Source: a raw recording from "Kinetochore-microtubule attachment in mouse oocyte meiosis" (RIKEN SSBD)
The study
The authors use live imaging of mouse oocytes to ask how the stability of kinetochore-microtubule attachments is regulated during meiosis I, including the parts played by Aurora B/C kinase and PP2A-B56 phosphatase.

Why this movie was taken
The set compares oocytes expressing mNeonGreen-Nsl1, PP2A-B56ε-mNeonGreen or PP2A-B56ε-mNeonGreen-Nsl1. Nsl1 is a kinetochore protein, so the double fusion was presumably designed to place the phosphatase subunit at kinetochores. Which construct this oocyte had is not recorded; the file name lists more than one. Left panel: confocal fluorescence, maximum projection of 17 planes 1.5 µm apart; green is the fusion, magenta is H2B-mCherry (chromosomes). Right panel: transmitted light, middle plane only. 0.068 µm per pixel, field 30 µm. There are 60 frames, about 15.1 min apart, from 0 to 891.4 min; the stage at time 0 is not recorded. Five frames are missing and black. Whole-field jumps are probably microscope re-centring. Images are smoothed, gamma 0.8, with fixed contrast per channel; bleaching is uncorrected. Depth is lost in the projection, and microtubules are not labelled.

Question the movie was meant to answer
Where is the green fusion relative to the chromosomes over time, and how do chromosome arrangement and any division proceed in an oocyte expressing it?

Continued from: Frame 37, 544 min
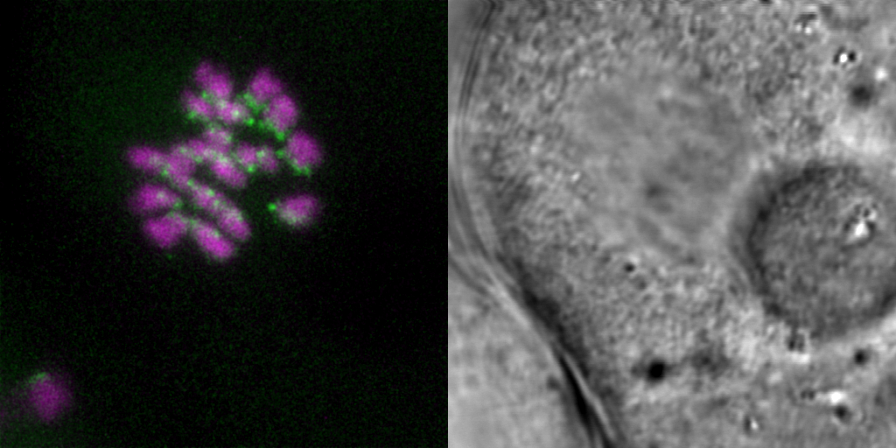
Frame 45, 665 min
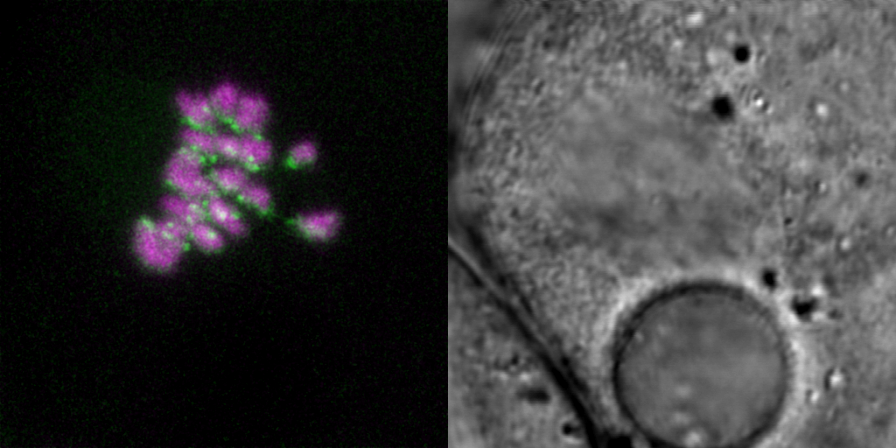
The oocyte is holding its meiosis II chromosomes near metaphase rather than separating sisters. The plate keeps a length of about 14 µm, while its width is already down to about 8 µm by 559 min, stays near 8–9 µm between 604 and 635 min and narrows to about 7 µm by 665 min. Chromosomes are therefore still shifting along the axis, or the spindle is rocking slightly.

Alignment is incomplete. The straggler drifts outward from about 6.5 µm from the plate's midline at 559 min to about 9 µm at 619–635 min, then lies near 8 µm, and a small chromosome at the plate's edge moves away between 619 and 650 min, to lie about 5–6 µm out on the same side. Their fusion dots face the plate with arms trailing outward, and a thin fusion-labelled strand extends from the straggler toward it. Probably their kinetochores are bound to microtubules from the far pole, or slide along bundles, without balanced biorientation. The small one could be a single chromatid.

Fusion over the chromosome arms keeps increasing relative to H2B-mCherry, by roughly another half, so it is no longer confined to kinetochores. The round body that moves beside the spindle carries no H2B-mCherry and is probably a vacuole.

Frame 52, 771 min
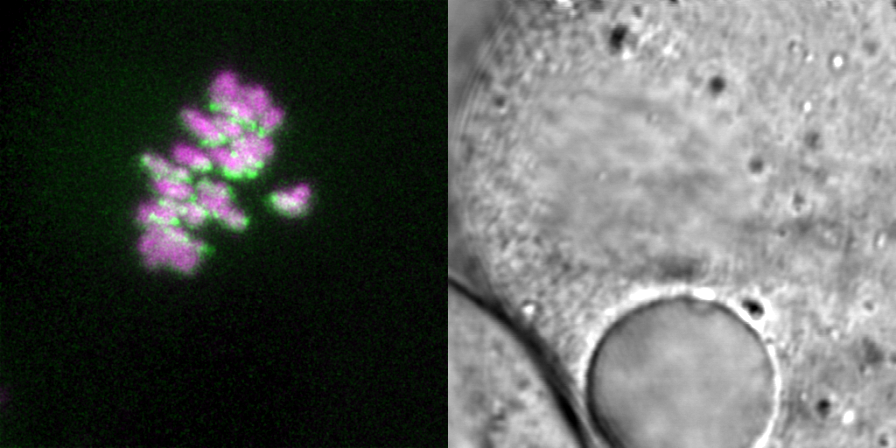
The oocyte is holding meiosis II near metaphase while still correcting alignment. The small chromosome that had left the plate is back at its edge by 680 min. By 695 min a small body lies outside near the straggler, perhaps the same one, but by 755 min it abuts plate chromosomes, so only the straggler clearly remains apart. Its kinetochores still face the plate and it has come roughly 2 µm nearer, from about 8 to 6 µm from the midline, mostly by 740 min, without joining. Some attachments therefore probably still turn over or slide, rather than being locked, although spindle tilt could mimic such shifts.

The plate stays about 14–15 µm long but bends and opens a gap between groups, so its chromosomes are not rigidly aligned. Clear streaks at 695 and 740 min run across it, supporting a persistent bipolar spindle. Sisters show no coordinated separation, as expected for metaphase II arrest. Fusion, H2B-mCherry and background all brighten together at 771 min, so imaging conditions explain that step. Relative to H2B-mCherry, the fusion over chromosome arms has roughly levelled off since 680–695 min after its earlier climb.

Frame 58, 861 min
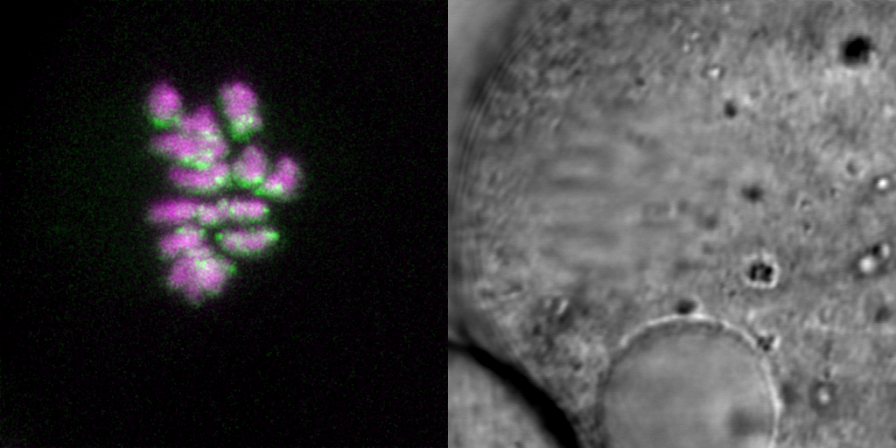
The oocyte is still in a metaphase II-like state, and its plate is loosening and rearranging rather than entering anaphase. By 786–801 min the plate opens into two files, one a neat row of rods with arms outward and fusion dots facing the gap. Separating sisters would lead with their kinetochores, so this polarity argues against anaphase II. A belt of chromosomes tilting into depth is more likely. The gap then mostly closes, while rods and streaks turn by about 20°, so the spindle is probably still rocking.

The straggler narrows to a fusion-rich tip toward the plate and abuts its edge chromosomes by 831–861 min. Its kinetochores are probably being pulled inward at last, although tilt could exaggerate the approach. A rod about 4 µm long now has dots at both ends along the streaks, suggesting stretched sisters or overlapping chromosomes.

Background fusion signal and H2B-mCherry both fall back from their 771-min peak, so that brief rise was an imaging effect. The fusion over chromosome arms holds its level relative to H2B-mCherry, so the slow gain of earlier hours has persisted; continued expression or binding to chromatin could explain it.

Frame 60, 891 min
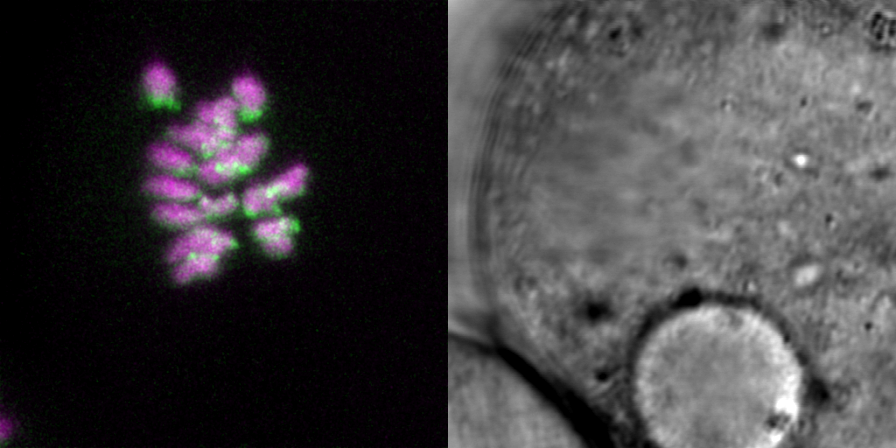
The oocyte ends the recording still in a metaphase II-like state, rearranging chromosomes without separating sisters. The opening between groups of the plate persists, and three parallel rods on one side keep arms outward and most visible fusion dots inward, again the wrong polarity for anaphase II.

Alignment remains dynamic. The probable straggler now overlaps a neighbouring chromosome, with fusion dots where they meet, while a chromosome at one end of the plate moves about 1 µm farther from its neighbours, its kinetochores still facing them. The rod with dots at both ends shortens in projection from about 4 to 3 µm and becomes lobed, which weakens my suggestion of steadily stretched sisters; tilt or separating overlaps could explain it. Transmitted-light streaks fade, so spindle tilt or a focus change is plausible.

Polar-body chromatin reappears at the field's edge. Overall, the oocyte completed an early, plate-less meiosis I, then imperfectly aligned meiosis II. That fits altered attachment stability, but without the construct's identity it cannot be assigned to kinetochore-targeted PP2A-B56.

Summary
This oocyte resumed meiosis as the recording began, dissolving its germinal vesicle by 15 min and resolving condensed bivalents by 60 min. The bivalents formed a prometaphase ring with kinetochores mostly facing inward (121–181 min), probably around a growing microtubule mass. An axis then emerged, and homologous kinetochores were pulled 3–4.5 µm apart by 242 min and up to about 5.5 µm by 257 min. Homologues apparently began separating by 272 min without an earlier metaphase plate; by 287–302 min one set had left, and the retained set had gathered. Polar-body extrusion is supported by the outlying set seen at 378 min.

The retained chromosomes stayed condensed, scattered over at least 30 µm by 393 min, and joined an elongated meiosis II array by 423 min. Most reached a plate by 468 min. From then to 891 min the plate widened, narrowed, opened and probably tilted, one straggler stayed 6–9 µm from the midline for hours before abutting the plate, but sisters did not visibly segregate. Throughout, kinetochore attachment probably generated the pulling and sliding, with chromokinesins pushing arms outward; microtubules and forces were not measured.

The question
The movie answers this partly. The fusion marks probable centromeres at 0 min, then kinetochores: inward-facing dots at 151 min, dots at opposite bivalent ends at 242 min (with faint streaks at the probable spindle poles), and single-ended dots leading apparent homologues at 272 min. It dims at kinetochores and occupies the midzone at 302 min, then returns to kinetochores in meiosis II (378–891 min), where it also gradually spreads over chromosome arms until about 695 min. Meiosis I proceeds from ring to stretched, staggered bivalents and early division without a plate; meiosis II aligns imperfectly and holds. Projection and the lost partner set prevent judging segregation accuracy. Without construct identity, an identified control or labelled microtubules, neither attachment stability nor a phosphatase effect can be established.

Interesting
First, homologues apparently separated without plate formation, only about 4–4.5 hours after envelope breakdown. Another oocyte of the set with similarly bright kinetochores (L25) also divided without a plate after about 4.5 hours, with chromosomes left in the midzone, while one with faint kinetochore signal (L13) split its bivalents more than an hour later, from a more ordered array. Stable but unbalanced attachments might have silenced the spindle checkpoint early; I am fairly confident of the sequence, not the cause, since these are single cells of unrecorded construct. Known constructs could be compared with Mad2 imaging, securin degradation and cold-stable microtubule assays.

Second, the fusion moved from kinetochores to the midzone at exit from meiosis I, then returned. This resembles the proposed hand-over of PP2A-B56 from BubR1 to KIF4A (PMC12357305) and favours a B56ε-containing construct over Nsl1 alone. L13 shows the midzone signal with only weak kinetochore signal, so bright kinetochores plus midzone here may mean the double fusion, a guess. KIF4A depletion or B56ε binding mutants, with labelled microtubules, would test it.

Third, meiosis II contained tiny bodies (393–423 min), two paired along the spindle axis, and later a persistent straggler. Some may be prematurely separated sisters, perhaps after lost centromeric cohesion. I am unsure, since end-on chromosomes look similar. Chromosome spreads with centromere counts, and imaging of Rec8 and Sgo2, could decide.

